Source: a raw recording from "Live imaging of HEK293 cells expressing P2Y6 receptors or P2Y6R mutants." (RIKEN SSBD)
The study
The authors study P2Y6, a Gq-coupled receptor for UDP, and how redox conditions relate to its internalization. This series films live human HEK293 cells expressing single cysteine-to-serine P2Y6 mutants (including C46S, C77S, C148S, C177S, C220S), one field per mutant, treated with UDP.

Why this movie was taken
It is the C220S recording, inferred to test the mutant's signalling. The single channel is inferred to be a cytosolic calcium dye, brighter with more calcium (probably Fura-2 at 340 nm, not a ratio), not a receptor label. Which cells carry the receptor is unknown. Left: fluorescence in grey, fixed contrast, gamma 0.75. Right: smoothed, background-subtracted dF/F against the mean of frames 8-17: dark grey no change; red, orange, yellow, white +25, +50, +75, +100% or more; blue -35%, light blue -70%; areas dim at baseline black. 49 frames, 10 s apart (archive value), 0 to 8 min. UDP dose and time are not recorded; addition near 3 min (frames 18-19, counting from 1) is inferred. No bleaching or motion correction: dye fading reads blue, movement gives paired red and blue edges. No scale; no wild-type or empty-vector recording available.

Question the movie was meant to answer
Does fluorescence change in cells expressing C220S P2Y6 when UDP is given, and if so when, in which cells and for how long?

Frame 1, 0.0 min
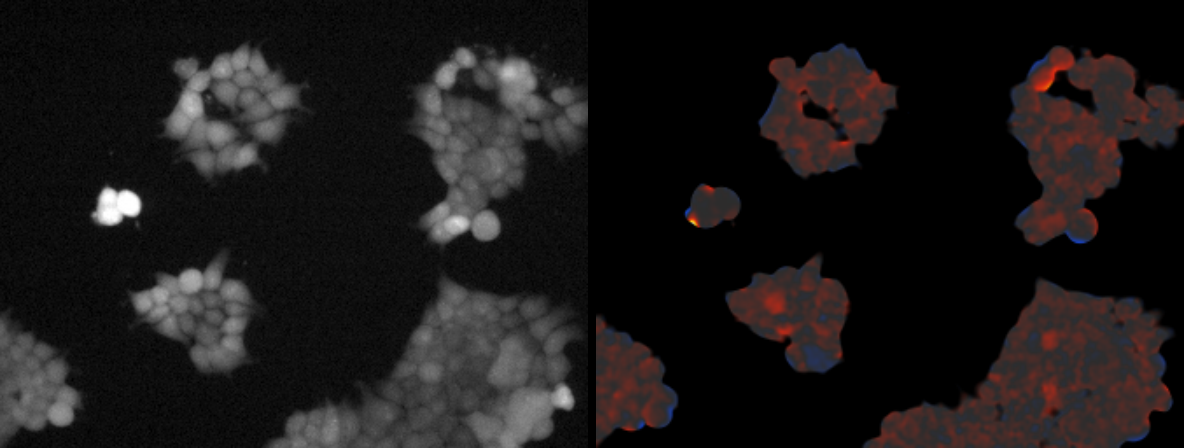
HEK293 cells, an epithelial-like human line, grow here as adherent islands expressing a P2Y6 receptor in which cysteine 220 is replaced by serine. When UDP binds P2Y6, the receptor normally activates Gq. Gq switches on phospholipase C-beta, which makes IP3, and IP3 opens receptors on the endoplasmic reticulum so that stored calcium floods the cytosol. Pumps then clear it, while store-operated entry can prolong the signal. UDP will test whether the mutant still drives this chain; a lost response could also mean that little receptor reaches the surface. HEK293 cells have other native nucleotide receptors, so a response would not by itself prove the mutant works.

The cells are now at rest, before the inferred UDP addition. No cell stands out with a convincing whole-cell calcium rise; most sit within a faint, patchy elevation over the later baseline, probably slow dye fading. The strongest changes, in a cell beside the gap in one island and around a rounded cell, are mostly one-sided or paired gains and losses along edges, which fit cells shifting rather than signalling. Rounded cells and a small isolated clump are brightest, but thickness and dye loading alone could explain that, so resting calcium cannot be compared between cells.

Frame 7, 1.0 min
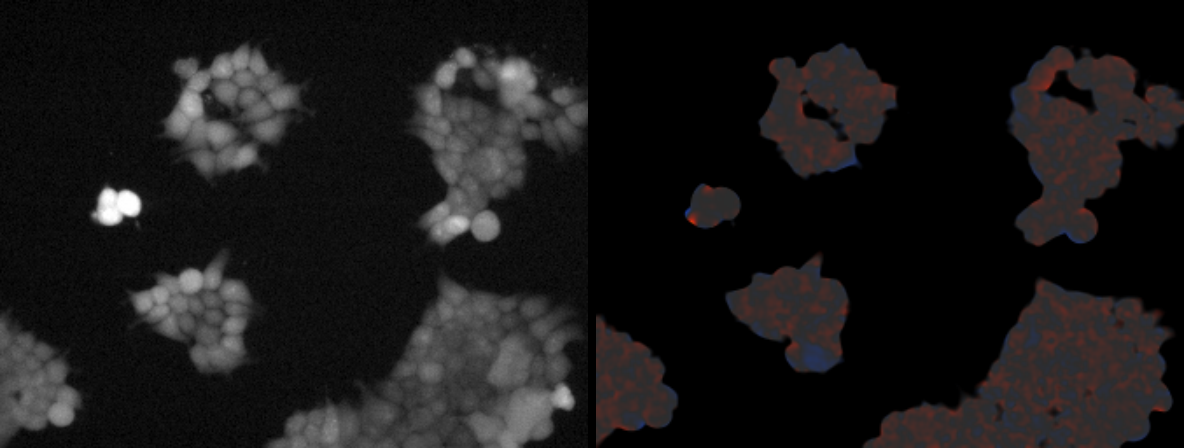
The cells stay at rest, with no cell or island launching a strong calcium rise. The faint elevation seen at the start declines gradually in all the islands, as expected from dye fading or a slow settling of resting calcium. This single-wavelength signal cannot separate the two, and some convergence is built in because the reference period begins just after this interval.

The cell beside the gap loses its excess steadily over the minute, while its opposite edge stays slightly low. That supports slow movement or reshaping over a calcium spike, though a small decaying rise could contribute. A central cell in the lower small island also relaxes toward baseline.

One interior cell of the large island does stir: it lifts by about 7 points across its body at 0.5 to 0.7 min and falls back within 10 s, perhaps a small spontaneous calcium release. One patch at the small island's lower end reads below its reference throughout, but its brightness holds steady, so its reference level is high rather than its calcium falling. So far, C220S-expressing cells show no sign of strong UDP-independent calcium signalling, leaving a fairly quiet background for the test.

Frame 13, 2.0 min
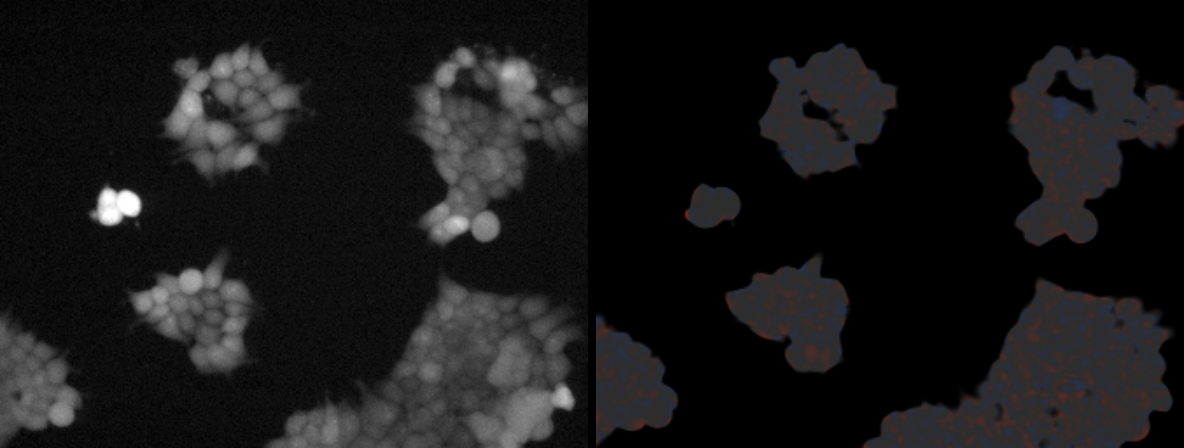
One cell at the lower end of the small island fires a brief calcium transient before the inferred UDP addition. It edges upward at 1.5 min, jumps by roughly 40 to 50% across its body at 1.7 min, loses half of that by 1.8 min and still holds about a quarter to a third of its peak gain at 2.0 min. The sudden whole-cell rise with no matching loss at an edge argues for calcium release, probably from IP3-sensitive stores, followed by fast pumping. A trace of nucleotide released by the cells, acting on native receptors or on C220S itself, could trigger it, as could basal receptor activity. The rise does not spread detectably to the neighbours.

This flash falls inside the reference period, so it raises that cell's baseline. It explains why the patch there read as low earlier, hides the calcium still left at 2.0 min, and makes the true peak somewhat larger than shown.

A cell below the gap in the other island goes from slightly high to slightly low, too weakly to separate calcium from movement. Elsewhere the cells stay quiet, so a later single-cell flash would not by itself show a UDP response.

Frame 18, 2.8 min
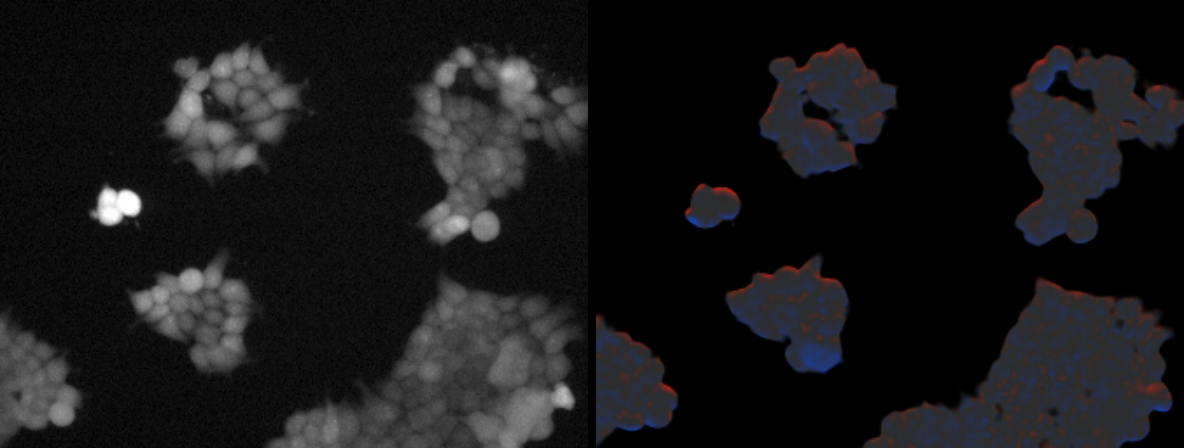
The lower cell of the small island finishes clearing its calcium flash. It drops below its reference by 2.2 min, falls a little further by 2.3 min, then stays low. Because its reference includes the flash, that plateau is probably true rest, so pumps needed roughly 30 to 40 s after the peak to clear the calcium. It does not fire again, and its neighbours stay quiet.

No island shows a UDP response yet. At 2.8 min, every island and the isolated clump abruptly gain signal along one side and lose it along the opposite side, all in the same direction. Cells cannot crawl together like that within 10 s, so the dish or stage has shifted, possibly nudged as UDP was added. Cell interiors remain flat or drift slightly down, consistent with dye fading, so C220S-expressing cells enter the test quiet.

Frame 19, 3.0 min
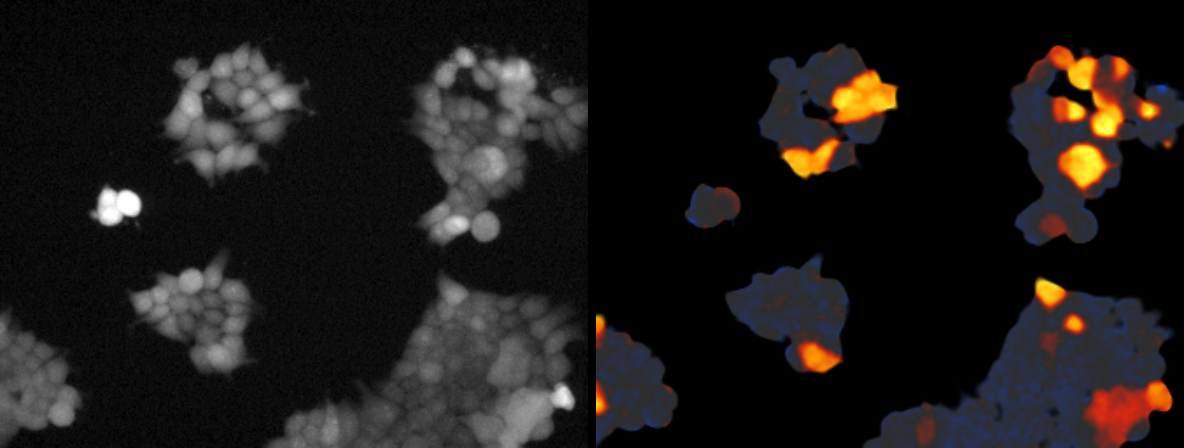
C220S-expressing cultures now respond: within one 10 s interval, scattered cells in all the larger islands, about a sixth of the cell area, release calcium almost together. Many gain roughly 50 to 75% across the whole cell body, while adjoining cells stay at baseline, giving sharp steps at cell borders. The synchrony across separate islands points to a stimulus arriving through the medium, almost certainly UDP, and the speed fits Gq, IP3 and store release. The cell-free medium also dims abruptly in this same interval, as if diluted, and the dish shift has largely relaxed, so fluid was probably added just now.

The mosaic probably reflects uneven receptor expression, as in transient transfection, so C220S may well still signal. Native receptors or ATP released by the fluid disturbance are weaker alternatives: wild-type HEK cells showed no significant calcium rise to 75 nM or 10 µM UDP in one study, although another reported one at 100 µM (PMC13669135), and this series' C177S culture shows the same nudge and dimming with almost no response. Weaker cells, such as the group at the large island's edge, may carry less receptor.

The small island's earlier flasher appears to fire again, so its stores still hold releasable calcium; its flash-raised reference understates this rise.

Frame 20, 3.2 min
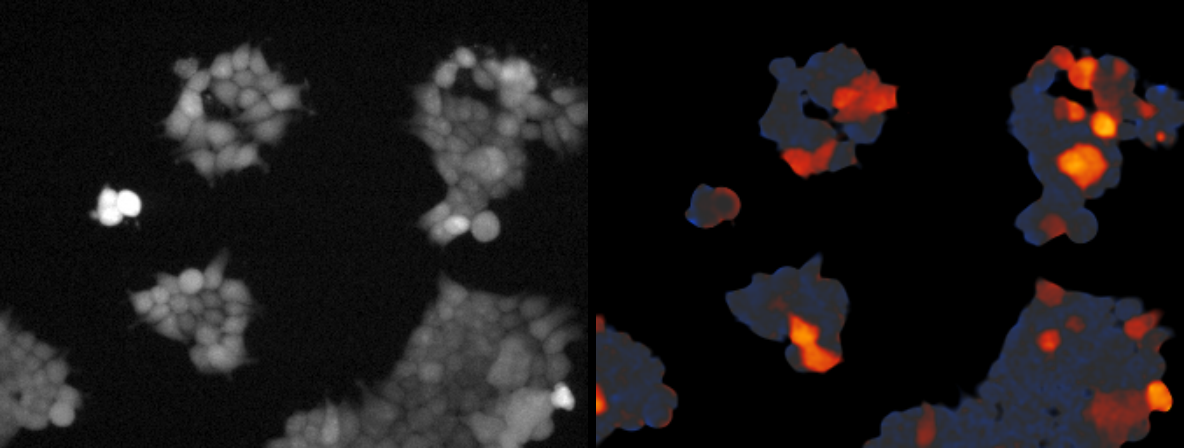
Most of the early responders are already clearing calcium: over these 10 s the responding groups around the ring-shaped island lose half to three quarters of their gain, falling to about +15 to 30%, and the cell at the large island's tip drops from above +60% to about +15%. SERCA and plasma-membrane pumps probably now outpace release as IP3 receptors inactivate. This is probably too early to credit receptor internalization, since P2Y6 is known to desensitize slowly.

Decay differs between cells. The large responding area in the neighbouring island falls less, to about +40 to 50%, and a central cell near it holds above +50%, perhaps because they sustain stronger IP3 production. The group at the large island's edge halves from an already weak +25%, so it was a weaker responder.

A few cells start late. The small island's flasher remains elevated while an adjoining cell jumps to about +50%, and two cells in the large island rise more modestly. Low receptor density could delay them; for the adjoining cell, ATP release or gap-junction spread is possible, since HEK293 cells make connexins 43 and 45 (PMC11346430). Most other cells still do not respond.

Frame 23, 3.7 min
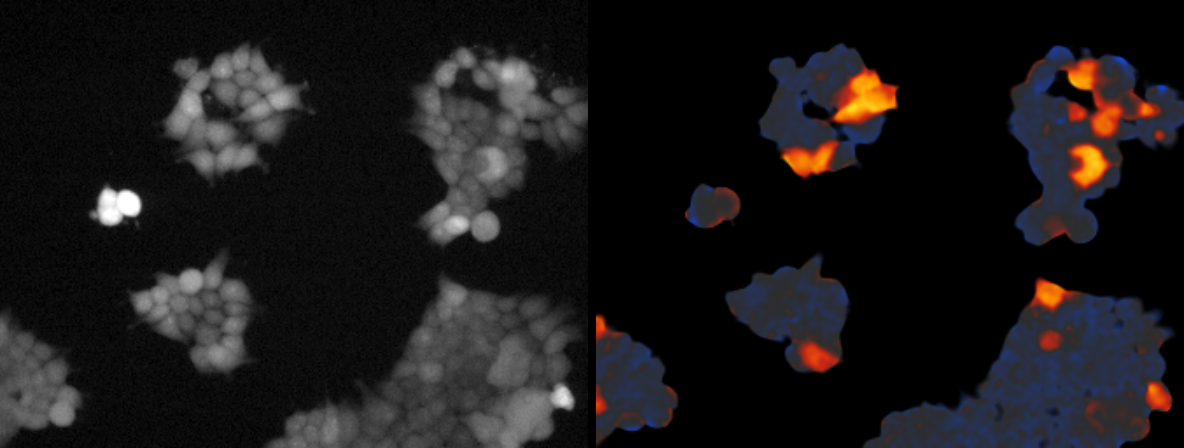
Calcium is now repeatedly released and cleared in the stronger responders. The ring-shaped island's groups and the large island's tip cell rebound to roughly +45 to 55% at 3.3 min. The tip cell and the middle of the ring's side group then dip to about +10 to 20% at 3.5 min and climb back to +45 to 50% at 3.7 min. The fall at 3.2 min was therefore a trough, not final clearance or serious store depletion. IP3 receptors probably open, inactivate and recover while pumps refill the stores, under continuing Gq drive. The cells do not share one rhythm: an inner cell of the side group stays up at 3.5 min and dips at 3.7 min, as its neighbours rise, and the ring's lower group already holds nearer a plateau. This, with flat unresponsive neighbours, argues against lamp flicker. The apparent 20 s period sits at the sampling limit, so true spikes could be faster.

Weaker cells drop back: the small island's late starter returns to baseline while its flasher stays raised, the large island's edge group nearly clears, and a cell further up that edge peaks at about +40% at 3.3 min and is back at rest by 3.5 min.

The neighbouring island's large responding area resolves into a part that clears to below +10% and a crescent that rebounds and stays near +50 to 60%, probably adjoining cells. Sustained signalling in a subset fits functional C220S receptors.

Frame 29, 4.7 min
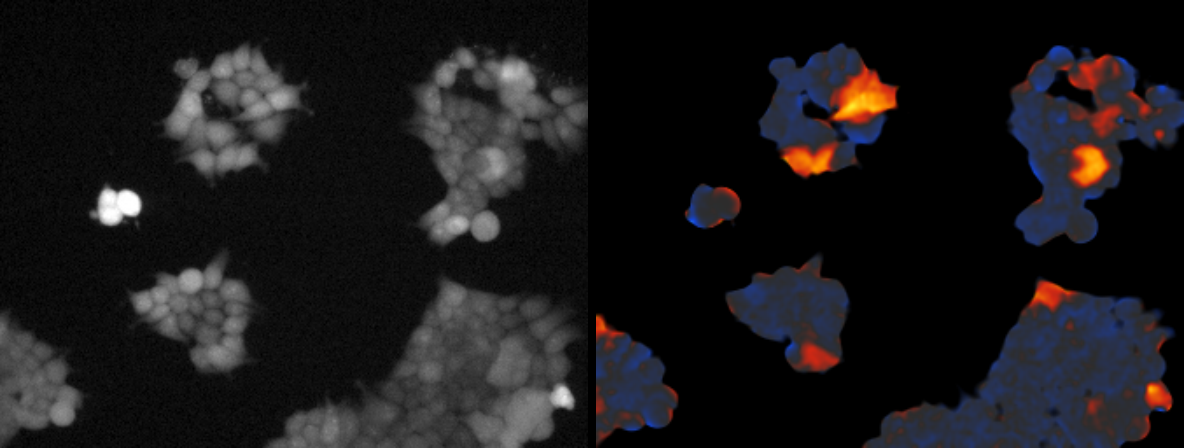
Many responding cells shift from spiking toward a sustained, raised calcium level, as expected when Gq drive persists and store-operated entry, IP3 release and pumping approach balance. The crescent in the neighbouring island holds about +55 to 60% at its core throughout, and most of the ring-shaped island's lower group holds about +45%. A responder bordering the gap falls at 3.8 min and then more slowly, and its central neighbour declines gradually; both keep under +20% by 4.7 min.

Oscillations continue in other cells, on two alternating schedules. The ring island's outer side cells and the large island's tip cell swing by less and less, peaking at 3.7, 4.0 and 4.3 min. An inner cell of the same ring group and a cell just behind the tip peak in between, at 3.8, 4.2 and 4.5 min. The inner ring cell swings between about +30 and +70% without weakening, whereas the cell behind the tip returns to baseline each time and its peaks fall from about +40 to +25%. Neighbouring cells therefore run their own cycles, although true periods may be under 20 s.

The small island's flasher stays raised, and most other cells remain unresponsive, drifting slightly down as dye fades. Signalling about 100 s after onset suggests limited desensitization if C220S carries it, but cannot measure internalization.

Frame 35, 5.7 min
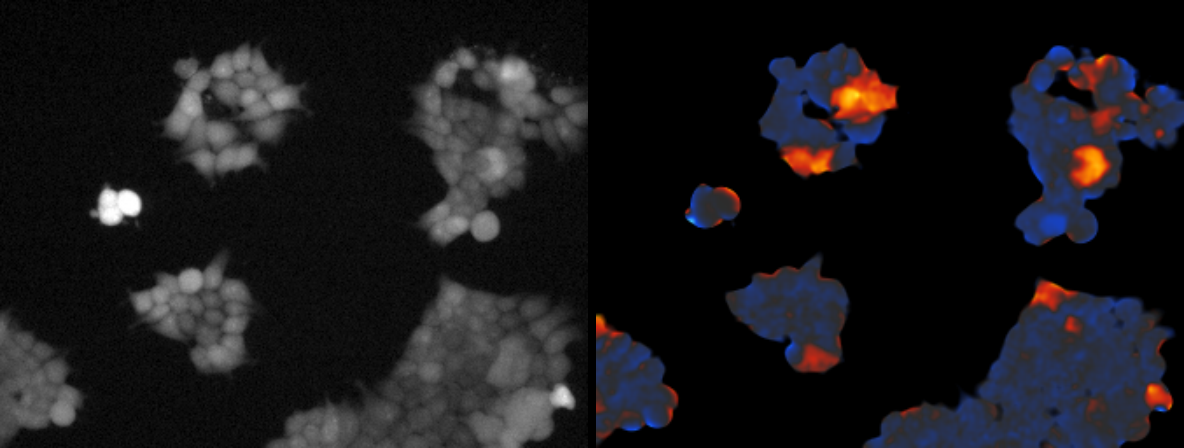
The small island's late starter releases calcium again after resting at baseline since 3.7 min, so it had only paused. Its calcium climbs gradually from 4.8 min to about +35 to 40% at 5.3 min, then clears within about 20 s. The slow climb suggests that weak IP3 production, perhaps from few receptors, brought refilled stores slowly to release threshold. It touches the still-raised flasher, so gap-junction spread or local ATP could also contribute.

Stronger responders mostly hold a plateau. The neighbouring island's crescent stays near +50 to 55% at its core, while the ring island's lower group slips slowly, through reduced drive, falling calcium entry or dye fading. Two cells of the ring's side group still oscillate out of step with each other, with swings of about 20 to 30 points. The cell behind the large island's tip, the earlier spiker, stops returning to baseline and hovers at about +10 to 20%.

A very bright cell in the neighbouring island's lower lobe, which had responded only weakly, dims by a further 15 to 20 points, far more than fading takes from nearby cells, while keeping its outline. Dye leak, thinning or a fall from unusually high resting calcium could each explain it.

No further group of cells joins in. Signalling persists about 160 s after onset, consistent with functional C220S.

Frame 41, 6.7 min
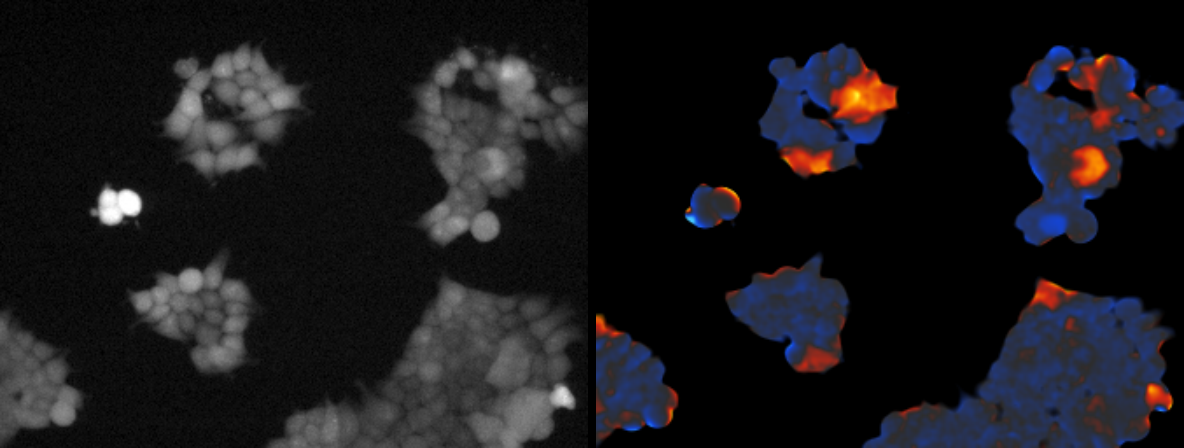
The strongest responders keep an elevated calcium level to 6.7 min, about 220 s after onset, though most are slipping slowly. The neighbouring island's crescent and the ring-shaped island's lower group lose a little signal with no abrupt fall. Weaker IP3 production, reduced calcium entry or dye fading could each explain this, since unresponsive cells also drift down.

The ring's side group still rises and falls slightly on alternate frames, peaking at 5.8, 6.2 and 6.5 min. Small cycles of IP3-driven release and refilling therefore probably continue on top of its plateau, although 10 s sampling may miss the true rhythm.

The large island's deeper cell fades most clearly, nearing baseline by 6.7 min, as expected if weak drive no longer outpaces its pumps. A cell nearer that island's far side shows only a faint, uneven rise, too small to call a new response. The small island's flasher stays modestly raised, and its late starter does not fire again. Persistent signalling still suggests limited desensitization, but does not identify the receptor responsible.

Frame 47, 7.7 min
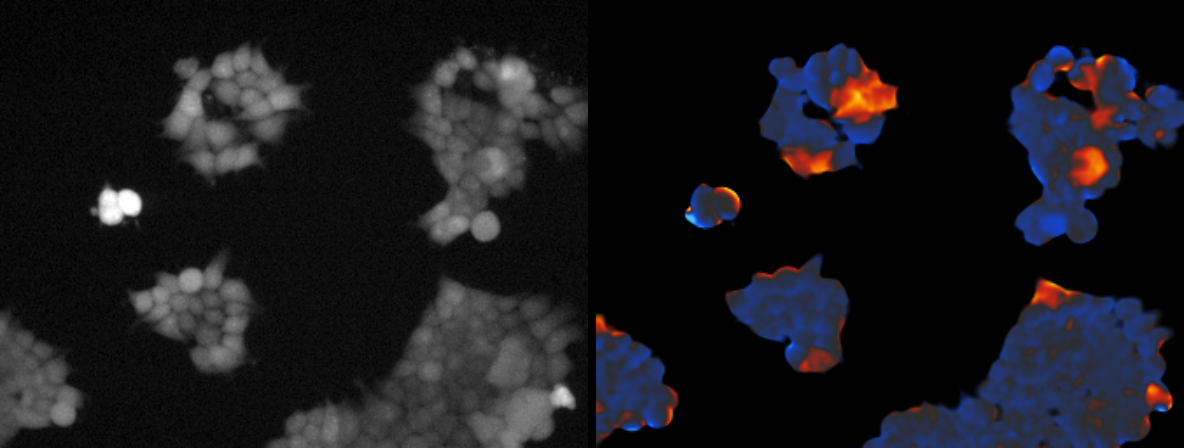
Calcium in the strongest responders stays raised to 7.7 min, about 280 s after onset, and no new cells join in. The ring-shaped island's side and lower groups and the neighbouring island's crescent hold most of their gain over this minute, although the crescent's core now stands at only a little over half its first peak. Continuing IP3 production and calcium entry probably still offset pumping, with only small fluctuations now distinguishable in the side group.

Weaker signals keep running down. The small island's flasher slowly loses signal, as expected if drive declines, though unresponsive cells also drift down with dye fading. The large island's interior shows only small, faint patches near baseline. Its tip cell stays raised, but the extra gain along its free edge may partly reflect movement.

The C220S culture therefore responds in a scattered minority of cells, some transiently and others for minutes. That fits a functional mutant with slow desensitization. The near-silent C177S culture of the same series makes a purely native response less likely, but without wild-type and empty-vector recordings it cannot be excluded, and the movie cannot show whether C220S weakens signalling or reveal internalization.

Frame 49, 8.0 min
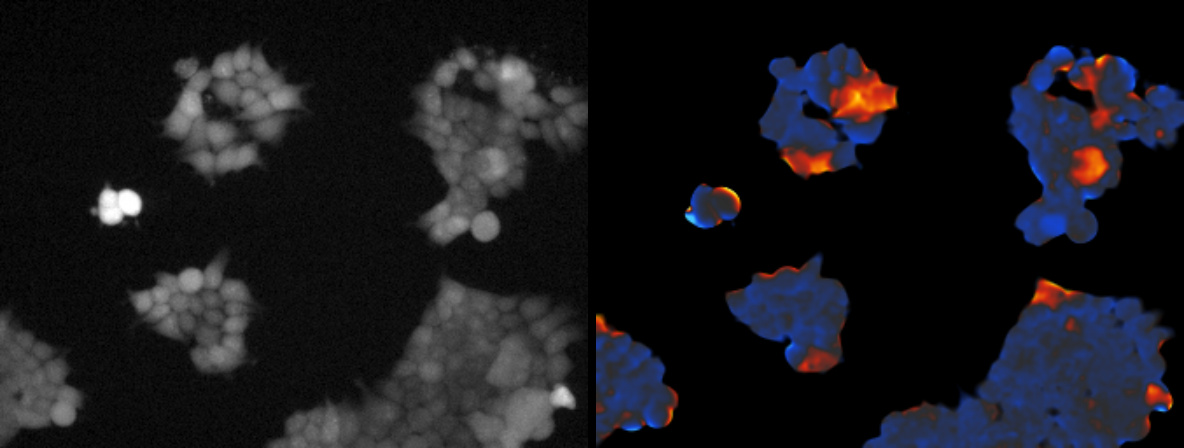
The strongest responders still hold raised calcium when the recording ends at 8.0 min, about 300 s after onset. The ring-shaped island's side and lower groups, the neighbouring island's crescent and the large island's tip cell barely change over these 20 s, so release plus entry probably still matches pumping. The movie therefore ends before their recovery and gives only a minimum response duration.

The small island's flasher stays weakly raised. A small patch just behind the tip cell strengthens slightly at 7.8 min and fades again by 8.0 min, too little to count as a new release. The isolated clump keeps paired gains and losses at opposite edges, which fit displacement rather than signalling.

No new cells respond. Persistent signalling remains compatible with functional, slowly desensitizing C220S receptors, but dye calcium cannot show whether they stay at the surface or signal after internalization.

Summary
HEK293 cells expressing C220S P2Y6 turn a nucleotide stimulus into calcium signals. The expected chain is Gq, phospholipase C-beta, IP3 and store release, opposed by pumps and prolonged by calcium entry; the dye reports only its calcium output. The cells were mostly quiet until 2.8 min, apart from one small-island cell that fired alone at 1.7 min and took 30 to 40 s to recover. A field-wide shift at 2.8 min and dimming of the medium by 3.0 min probably mark fluid addition. At 3.0 min, scattered cells in separate islands rose by roughly 50 to 75% within one 10 s interval, fell to about +15 to 50% by 3.2 min and rebounded at 3.3 min. Some then oscillated, out of step with their neighbours, until nearly 6 min, while others settled on plateaus, probably where release plus entry balanced pumping. One weak responder rested at baseline and fired again around 5.3 min. The strongest responders declined slowly but stayed raised at 8.0 min, while most cells never responded and drifted down as dye faded.

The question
Yes, fluorescence rises, but only in a minority of cells, about a sixth of the cell area at 3.0 min: groups in the ring-shaped and neighbouring islands, the large island's tip and a few others. The rise starts at 3.0 min, is clear at 3.7 min against 2.8 min, and persists in the strongest responders to 8.0 min, at least 300 s. Weaker cells respond for seconds to a few minutes. The movie clearly answers when, where and for how long fluorescence changes. It answers less firmly whether C220S P2Y6 signals, because receptor-bearing cells are unmarked and UDP timing is inferred. Two comparisons favour the receptor: the C177S culture shows the same addition marks but almost no response, and wild-type HEK cells showed no significant calcium response to 75 nM or 10 µM UDP in one study, though another reported one at 100 µM (PMC13669135). The C46S, C77S and C148S cultures respond at the same frame over about a quarter to a third of their cell area. Expression may differ and each mutant has one field, so signalling strength still cannot be judged without wild-type and empty-vector recordings, and internalization is not measured.

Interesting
1. Responders often adjoin one another in groups (3.7 min). They may be sisters inheriting the same transfected DNA, or be coupled by gap junctions, which HEK293 cells form from native connexins 43 and 45 (PMC11346430). Neighbours in one group oscillating out of step (3.5 to 5.7 min) argue against tight coupling. The grouping is fairly certain, the cause is not. A tagged receptor and a gap-junction blocker would separate these explanations.

2. Responders in the same dish plateau, oscillate or fire intermittently (3.3 to 5.7 min), and about two fifths of the responding area is still raised at 8.0 min, against roughly 5 to 15% in the C46S, C77S and C148S cultures. Receptor density could set IP3 drive and so the pattern, or C220S could desensitize more slowly. I am confident that patterns differ, but not of the true periods at 10 s sampling, nor of a mutant effect from single fields. Film at 1 s or faster with graded UDP and measured receptor levels in replicate dishes; removing external calcium would test whether entry sustains the plateaus.

3. The cell that fired alone at 1.7 min responded again at 3.0 min and stayed raised. This may be more than coincidence: the patches that flickered before addition in the C46S, C77S and C148S cultures also responded afterwards, while the C177S culture had no comparable flickers. A receptor sensing nucleotides released by the cells, or active without ligand, would explain both. Some of the C46S patches may involve movement, so this is suggestive only. Compare spontaneous firing in receptor-positive and vector cells, with apyrase or a P2Y6 antagonist.

